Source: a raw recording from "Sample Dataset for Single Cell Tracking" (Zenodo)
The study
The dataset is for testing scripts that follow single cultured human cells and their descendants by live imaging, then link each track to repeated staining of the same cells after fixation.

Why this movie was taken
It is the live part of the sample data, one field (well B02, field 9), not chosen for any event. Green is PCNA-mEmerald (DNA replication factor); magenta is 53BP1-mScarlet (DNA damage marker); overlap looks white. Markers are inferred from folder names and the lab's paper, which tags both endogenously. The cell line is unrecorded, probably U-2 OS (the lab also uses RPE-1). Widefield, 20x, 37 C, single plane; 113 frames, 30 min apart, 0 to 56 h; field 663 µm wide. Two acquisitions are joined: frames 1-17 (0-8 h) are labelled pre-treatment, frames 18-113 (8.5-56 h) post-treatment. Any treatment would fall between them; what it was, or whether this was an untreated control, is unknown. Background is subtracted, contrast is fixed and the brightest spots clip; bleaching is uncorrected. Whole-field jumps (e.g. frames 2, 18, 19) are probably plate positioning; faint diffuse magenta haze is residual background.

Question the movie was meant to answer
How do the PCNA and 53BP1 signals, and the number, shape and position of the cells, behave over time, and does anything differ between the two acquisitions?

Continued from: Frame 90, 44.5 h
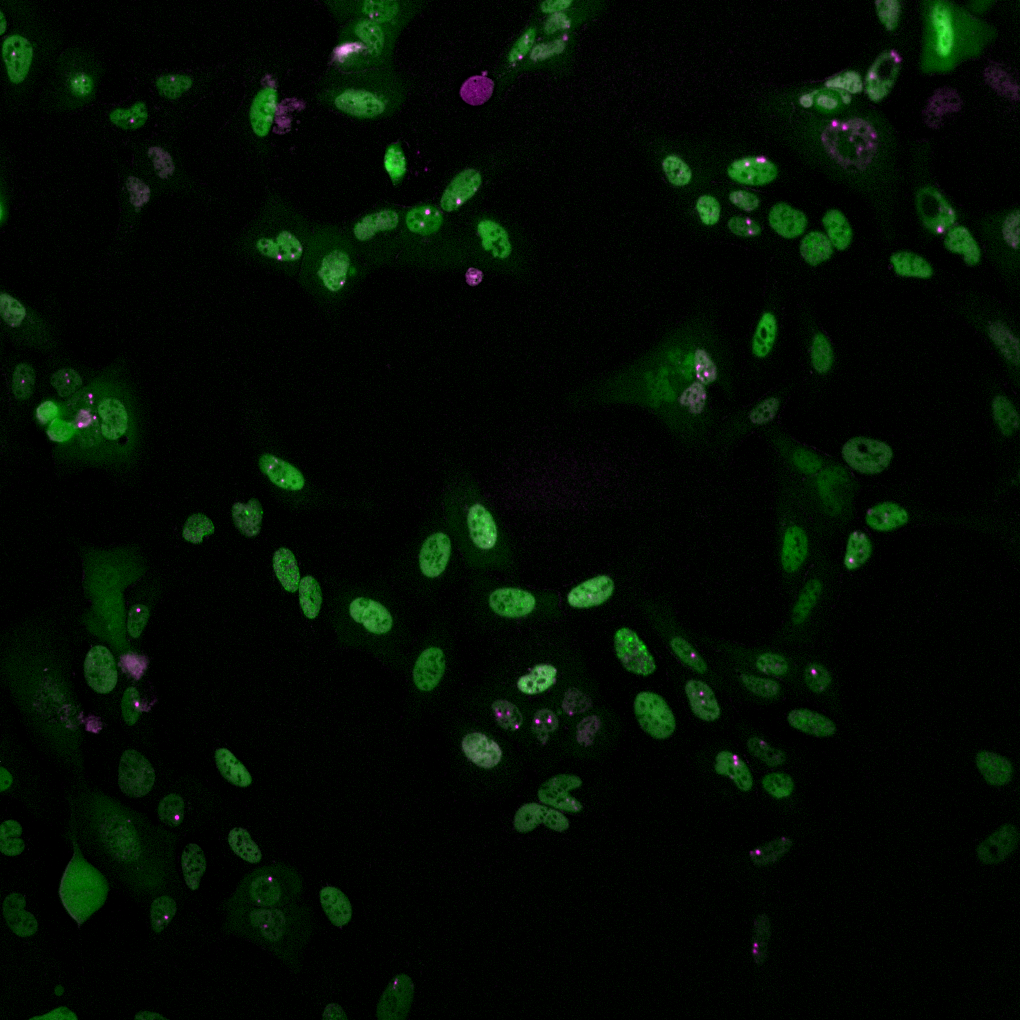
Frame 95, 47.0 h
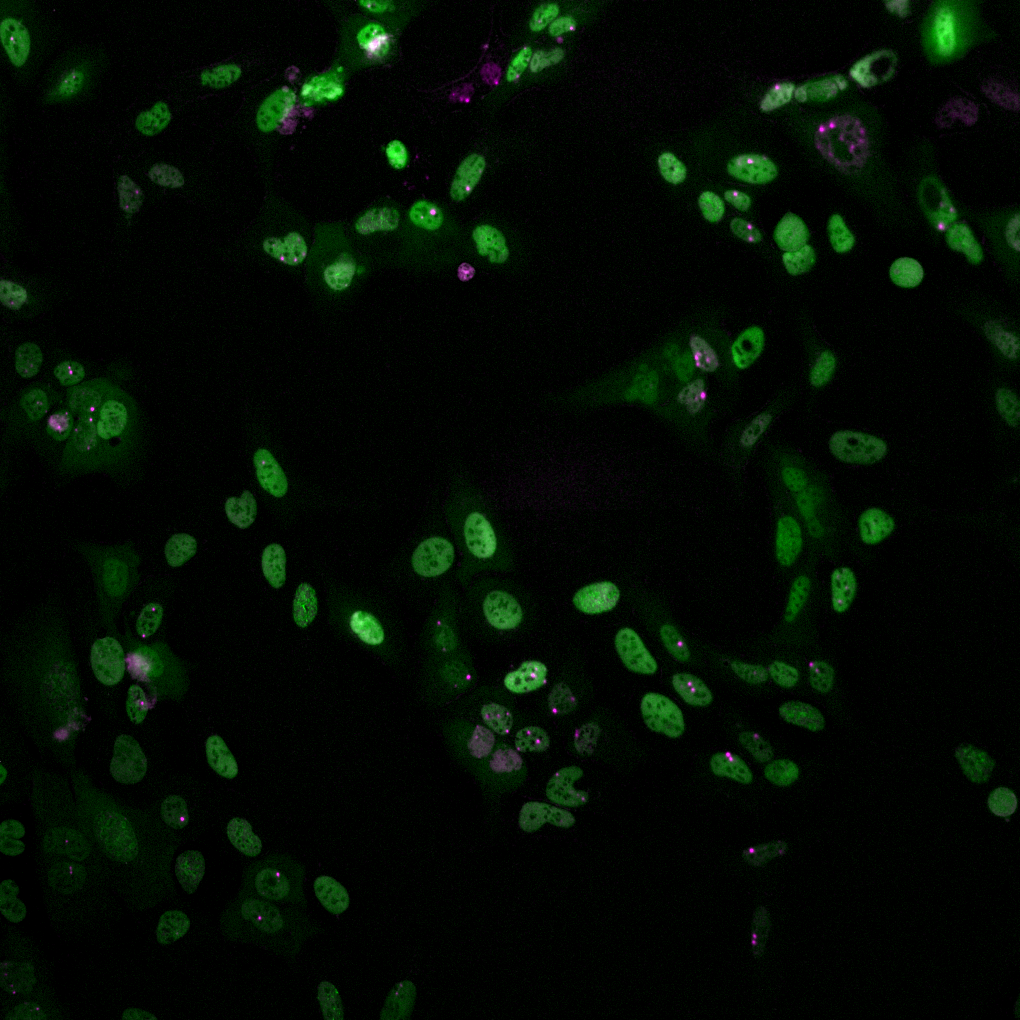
Neighbouring cells finish mitosis together, within an hour. Two lower-central cells release PCNA at 45 h and are each two daughters by 45.5 h. One pair has 53BP1 foci by 46 h; the other stays diffusely 53BP1-rich and PCNA-poor, so body formation differs between lineages. The PCNA-filled lower-left cell splits by 45 h and the 53BP1-rich top cell by 45.5 h. The left cell that separated into two parts at 43.5 h now has two spread daughters with faint nuclei. Two right-hand cells are newly round at 47 h, consistent with mitosis.

Two left-centre sisters complete S phase out of step: one nucleus's PCNA foci coarsen, dwindle and vanish by 46.5 h while the other's persist. A nearby nucleus also turns smooth by 46.5 h, and a lower-central one already by 45 h, probably entering G2.

A top nucleus collapses into bright, ragged material between 46.5 and 47 h, probably apoptosis. A left-centre nucleus shrinks and brightens, either dying or condensing for mitosis.

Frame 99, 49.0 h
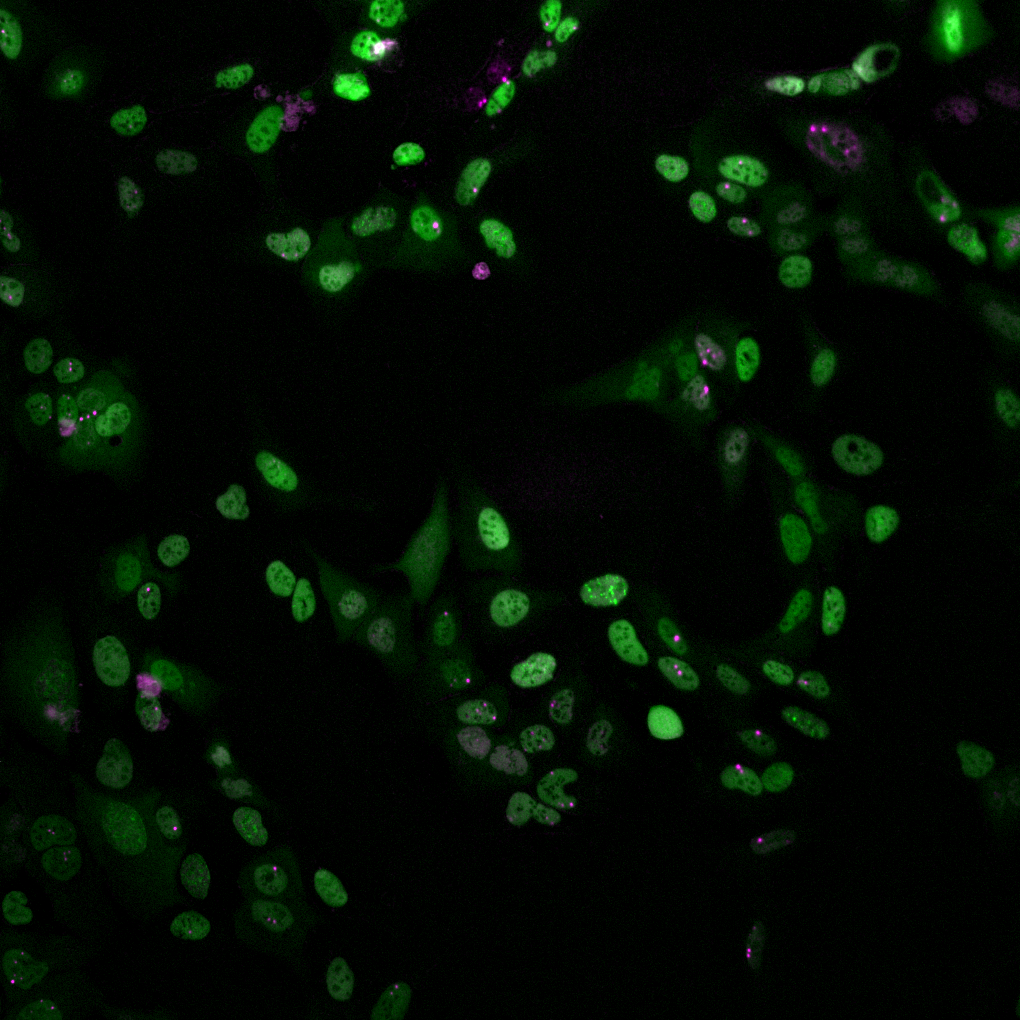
Mitosis stays fast and clustered. Both right-hand round cells split by 47.5 h, and two further upper-right cells become pairs of weak-PCNA nuclei by about 48 and 49 h. A lower-left cell rounds by 48 h and is two cells by 49 h. The shrunken, bright left-centre nucleus proves to be mitotic: it is pinched in two at 47.5 h, and its daughters are spreading by 48 h, with diffuse 53BP1 and no distinct foci yet. PCNA drains from the upper of the central nuclei from 48.5 h and fills a tapered cytoplasm by 49 h, probably nuclear envelope breakdown, while a lower-central neighbour has just rounded.

The lagging left-centre sister now leaves S phase: its PCNA foci coarsen, dwindle to a few at 48.5 h and are gone at 49 h, about 2.5 h after its sister's. A central-right nucleus progresses from fine to coarse foci, suggesting mid-to-late S phase. A lower-central nucleus loses its bright 53BP1 focus by 49 h, consistent with resolution, though drift out of focus is possible.

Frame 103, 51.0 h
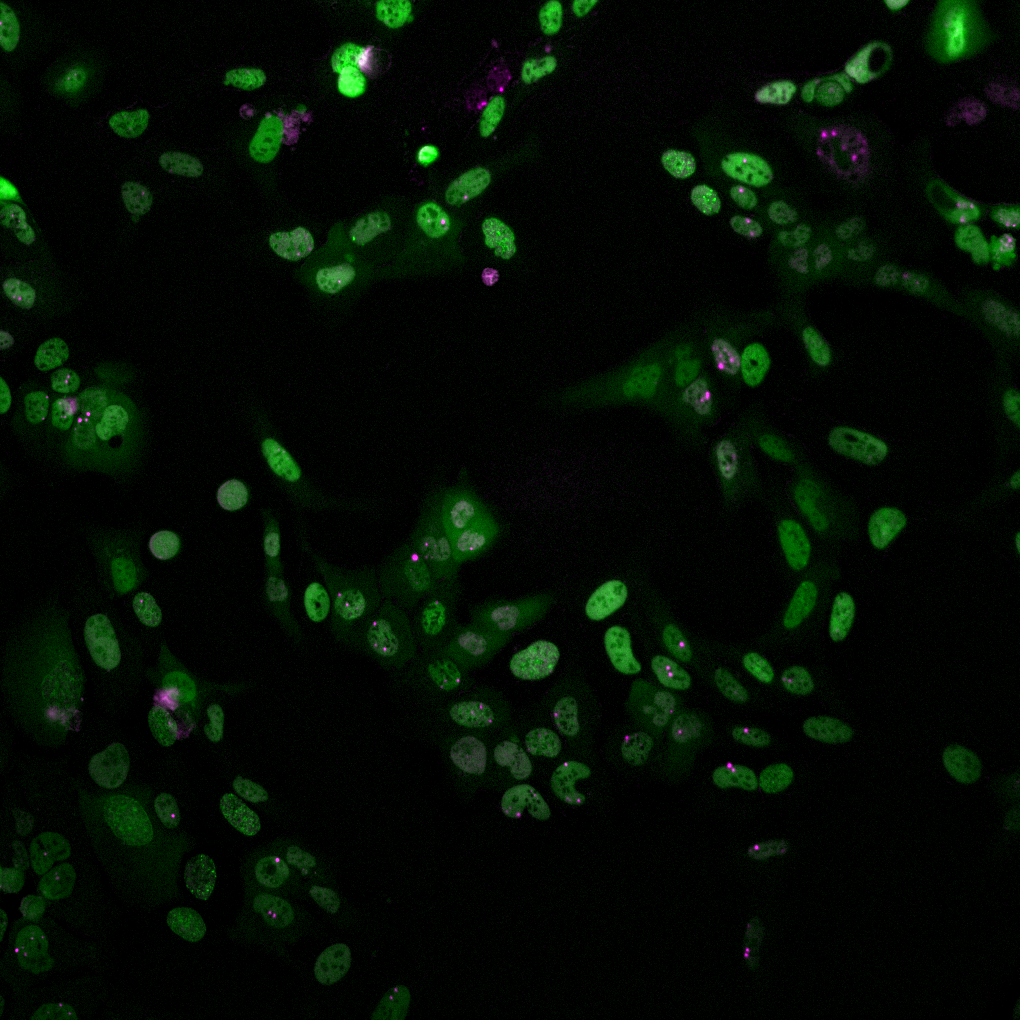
Neighbouring cells pass through mitosis almost in step, and very fast. The tapered central cell divides by 49.5 h, supporting nuclear envelope breakdown there. The two smooth nuclei beside it are both in interphase at 49.5 h, yet their cells are round at 50 h, split by 50.5 h and are spreading as weak-PCNA daughters by 51 h. The lower-central round cell, a lower-left cell, an upper-right cell and one of two adjacent left-centre cells also divide, while that last cell's neighbour stays in interphase. Two more left-side cells have just rounded at 51 h.

The central-right nucleus loses nearly all its coarse PCNA foci by 49.5 h and is smooth by 50 h, ending S phase; two upper-right nuclei now show fine foci, probably replicating.

Two left-centre nuclei, probably those born around 47.5 h, gain 53BP1 foci from 49.5–50 h, and one of the tapered cell's daughters has a bright focus by 50 h, consistent with G1 bodies.

A top nucleus shrinks and brightens and a right-edge cell turns ragged by 51 h, possibly deaths.

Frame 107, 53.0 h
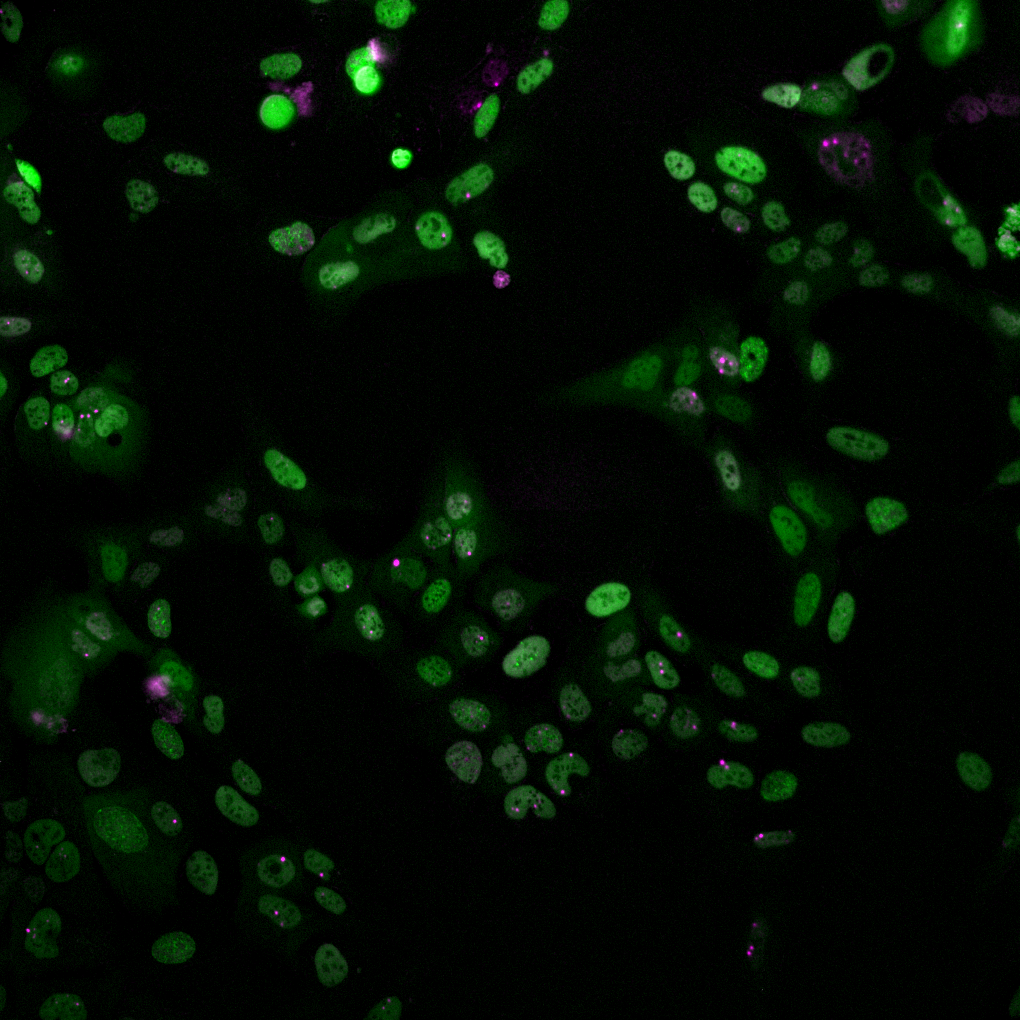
Mitosis still runs fast and normally in most cells. The two left-side round cells are already pairs of daughters by 51.5 h; their nuclei remain poor in PCNA, with diffuse 53BP1 and no prominent foci by 53 h. A central cell and a lower-left cell beside the giant, both in interphase at 51.5 h, are round at 52 h, and each has two weak-PCNA nuclei by 53 h. A left-centre cell, rounded by 52.5 h, is a small pair at 53 h. An upper-left cell touching 53BP1-channel debris rounds by 52.5 h, consistent with mitotic entry.

S phase also ends in several nuclei: the large lower-central nucleus still has fine PCNA foci at 52.5 h but is smooth at 53 h, and two upper-right and two lower-left nuclei have lost foci too, probably entering G2. A right-centre nucleus instead gains PCNA foci, probably replicating.

The ragged right-edge cell breaks into bright blebs, strengthening the reading of apoptosis, while the compact top cell stays condensed, consistent with death.

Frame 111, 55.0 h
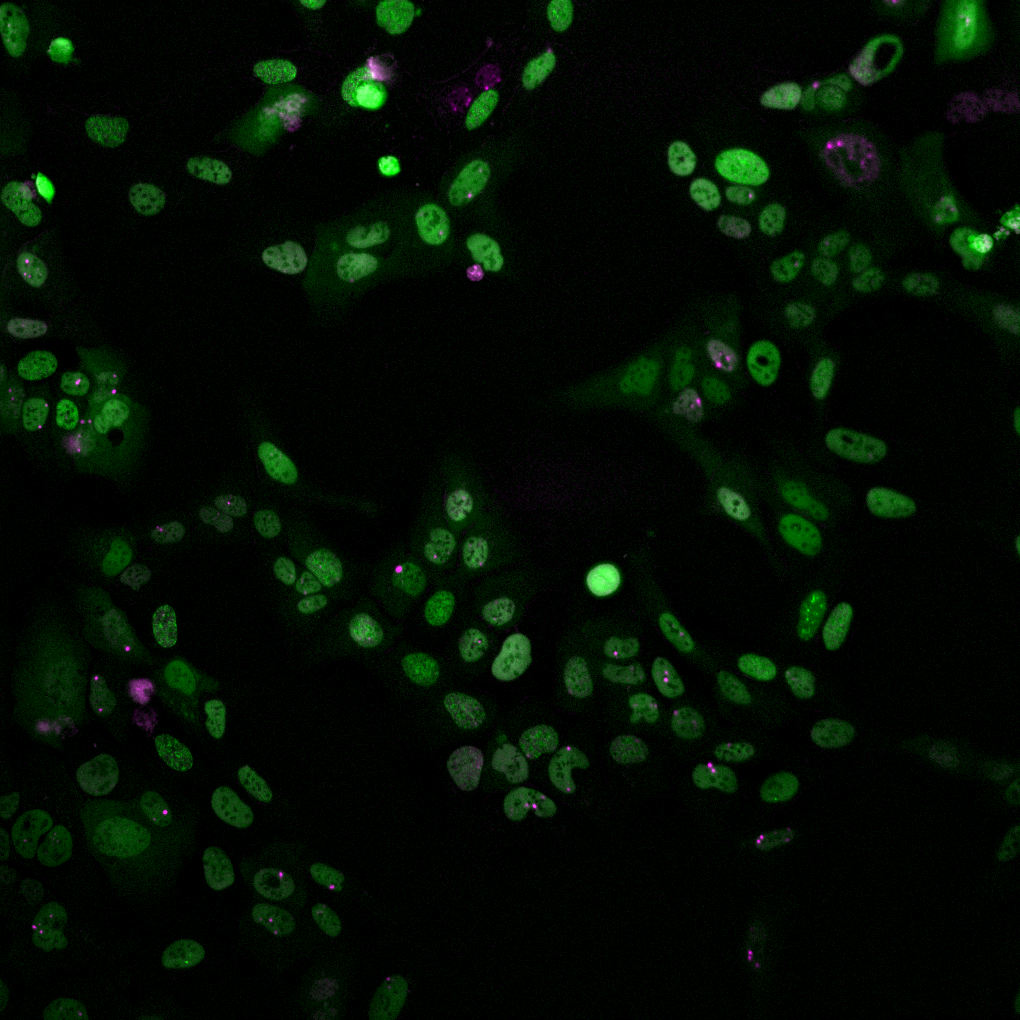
The culture is still dividing near the end of the recording, so no late cell-cycle block has developed. The bright central cell stays in interphase until 54 h, contracts by 54.5 h and is round at 55 h, consistent with mitotic entry. The lower-right cell is round at 53.5–54 h and has formed two spread, weak-PCNA cells by 54.5–55 h. A bottom-left cell rounds at 54 h and leaves two faint nuclei by 55 h. The daughters beside the lower-left giant now have 53BP1 foci, probably G1 bodies.

Several nuclei also complete S phase: an upper-left nucleus shows coarse PCNA foci at 54 h and is smooth by 54.5 h, and right-hand and lower-right nuclei follow similar courses.

Outcomes remain mixed. The upper-left round cell pinches in two at 53.5 h, but then spreads over the debris beneath it without clearly separate daughters, so whether cytokinesis held is uncertain. An upper-right cell still holds several small nuclear lobes, suggesting missegregation or an enclosed neighbour. A top-left cell condenses at 55 h, either dying or rounding for mitosis.

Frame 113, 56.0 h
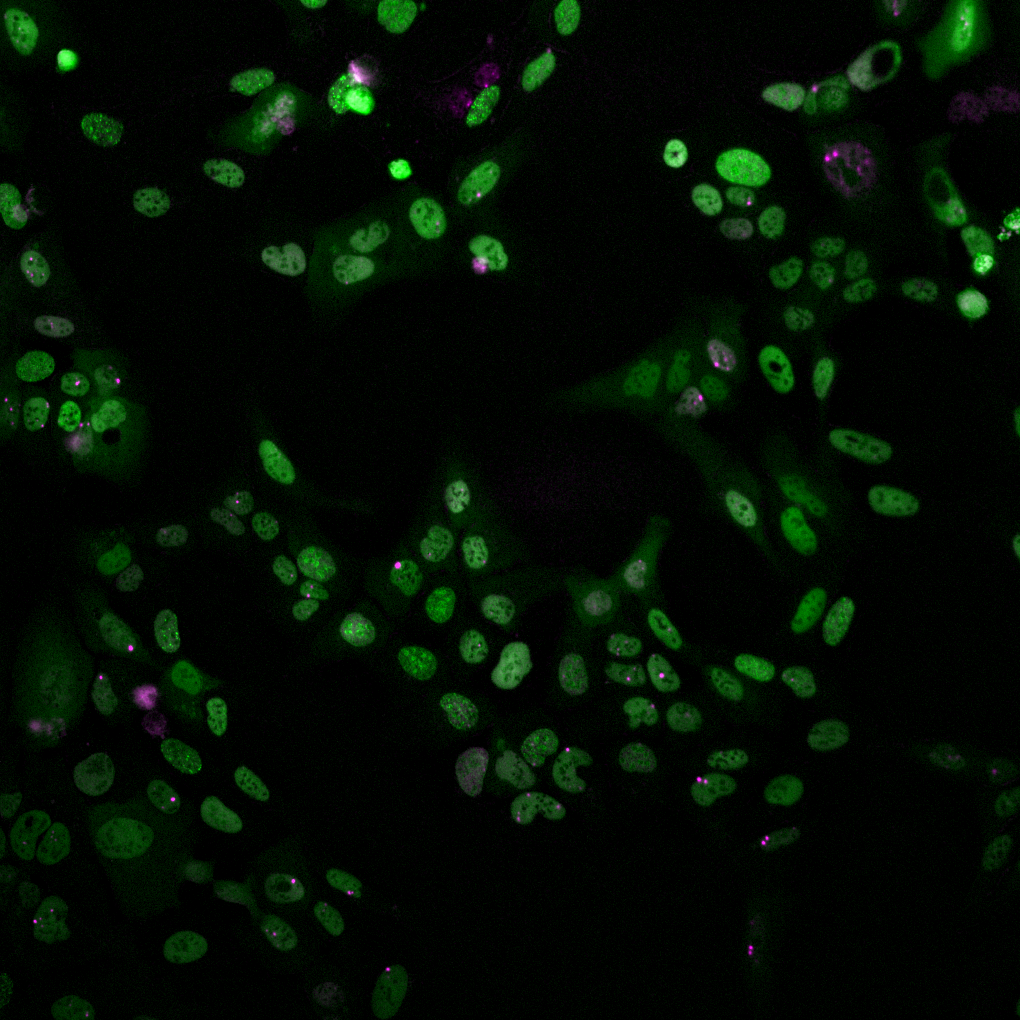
The culture ends still proliferating. The central round cell, contracted by 54.5 h, is two joined round cells at 55.5 h and two spreading daughters at 56 h, with weak nuclear PCNA, cytoplasmic PCNA and diffuse 53BP1. A lower-left cell, in interphase at 55 h, fills with PCNA by 55.5 h and splits by 56 h. A right-edge cell is newly round, consistent with mitotic entry.

A right-hand nucleus loses its coarse PCNA foci by 55.5 h, probably entering G2, while a lower-left one is dwindling to few foci and an upper-left one gains them. At the left edge, a condensed cell abruptly loses PCNA, leaving thready 53BP1-channel residue, probably through rupture. The condensed top-left cell shrinks further, favouring death.

Across 56 h, nuclei rose from about 45 to well over 100. Cycling, 53BP1 foci and deaths occurred in both acquisitions; abnormal divisions were noted mainly after the join, but without a control or known treatment the cause stays open.

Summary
These human cells replicate their DNA, divide and repair inherited damage in repeated cycles. PCNA foci mark replication: fine foci coarsen, dwindle and become smooth, probably as G2 begins. At mitosis the cell rounds and PCNA fills it. Most daughters appear within one to two hours, initially with little nuclear PCNA. Many then form 53BP1 foci, probably G1 bodies over inherited lesions.

The central sisters link these steps. Born at 11–11.5 h, they form foci by 14 h, largely clear them as PCNA rises, replicate by 21–23 h, finish at about 24.5–25.5 h and enter mitosis at 30–31 h: a cycle of 19–20 h with a G2 of 5.5–6 h.

Division continues to 56 h, taking the field from about 45 nuclei to well over 100. Some cells fail: lower-central daughters re-form lobed nuclei at 18.5–20 h, and two cells stay round without dividing and die, one after about 13 h and one that begins to bleb after about 6.5 h. The lower-left giant divides into two large cells.

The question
Partly answered. The 30 min sampling shows S-phase exit, mitosis and 53BP1 focus turnover clearly; early S phase and exact counts are less certain at 20x. Automated counts give a doubling time of about 30 h before 8 h and 34 h after, so growth does not break at the join. It is slower than the central cycle because some cells stall or die. Median nuclear PCNA stays steady, while median 53BP1 roughly halves by 42 h without a lasting step at the join, so bleaching probably contributes and late foci may be undercounted. About half of nuclei carry foci in both acquisitions.

Abnormal divisions were noted mainly after 8 h, but that period is six times longer and more crowded. Without a control or known treatment, the movie cannot assign a cause.

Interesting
1. Some damaged cells seem to leave the cycle. The large upper-right nucleus goes from 2–5 to about 15 53BP1 foci between 10 and 15 h, nearly doubles in area and halves its PCNA signal by 29 h, and keeps its foci to 56 h. PCNA loss marks cell-cycle exit elsewhere [PMC5464964]. Two lower-right daughters born near 30.5 h also keep foci and low PCNA. This suggests arrest or senescence, with moderate confidence; p21, p53 and Ki-67 staining would test it.

2. G2 length varies widely. Two upper-left nuclei divide about 18 and 30 h after losing PCNA foci. The two cells that died round had shown no clear foci for 22 and 30 h beforehand, and a bright left-centre nucleus shows none for 56 h. Damaged G2 cells can recover or exit permanently [PMC6156224]; whether long G2 promotes mitotic failure is a guess. Cyclin B1 imaging would test it.

3. Two upper-right nuclei become rings. Each cavity appears 1.5–2 h after division and grows over about 15 h to roughly 200 µm², which favours an expanding vacuole or inclusion over a hole fixed at mitosis. Confidence is low; confocal lamin and membrane labels would separate these.

4. Dying cells lose PCNA within one frame but leave 53BP1-channel residue (8–8.5, 35–35.5 and 41–41.5 h). Membrane rupture could release soluble PCNA, though autofluorescence may explain the residue. A membrane-impermeant DNA dye and untagged cells would test this.

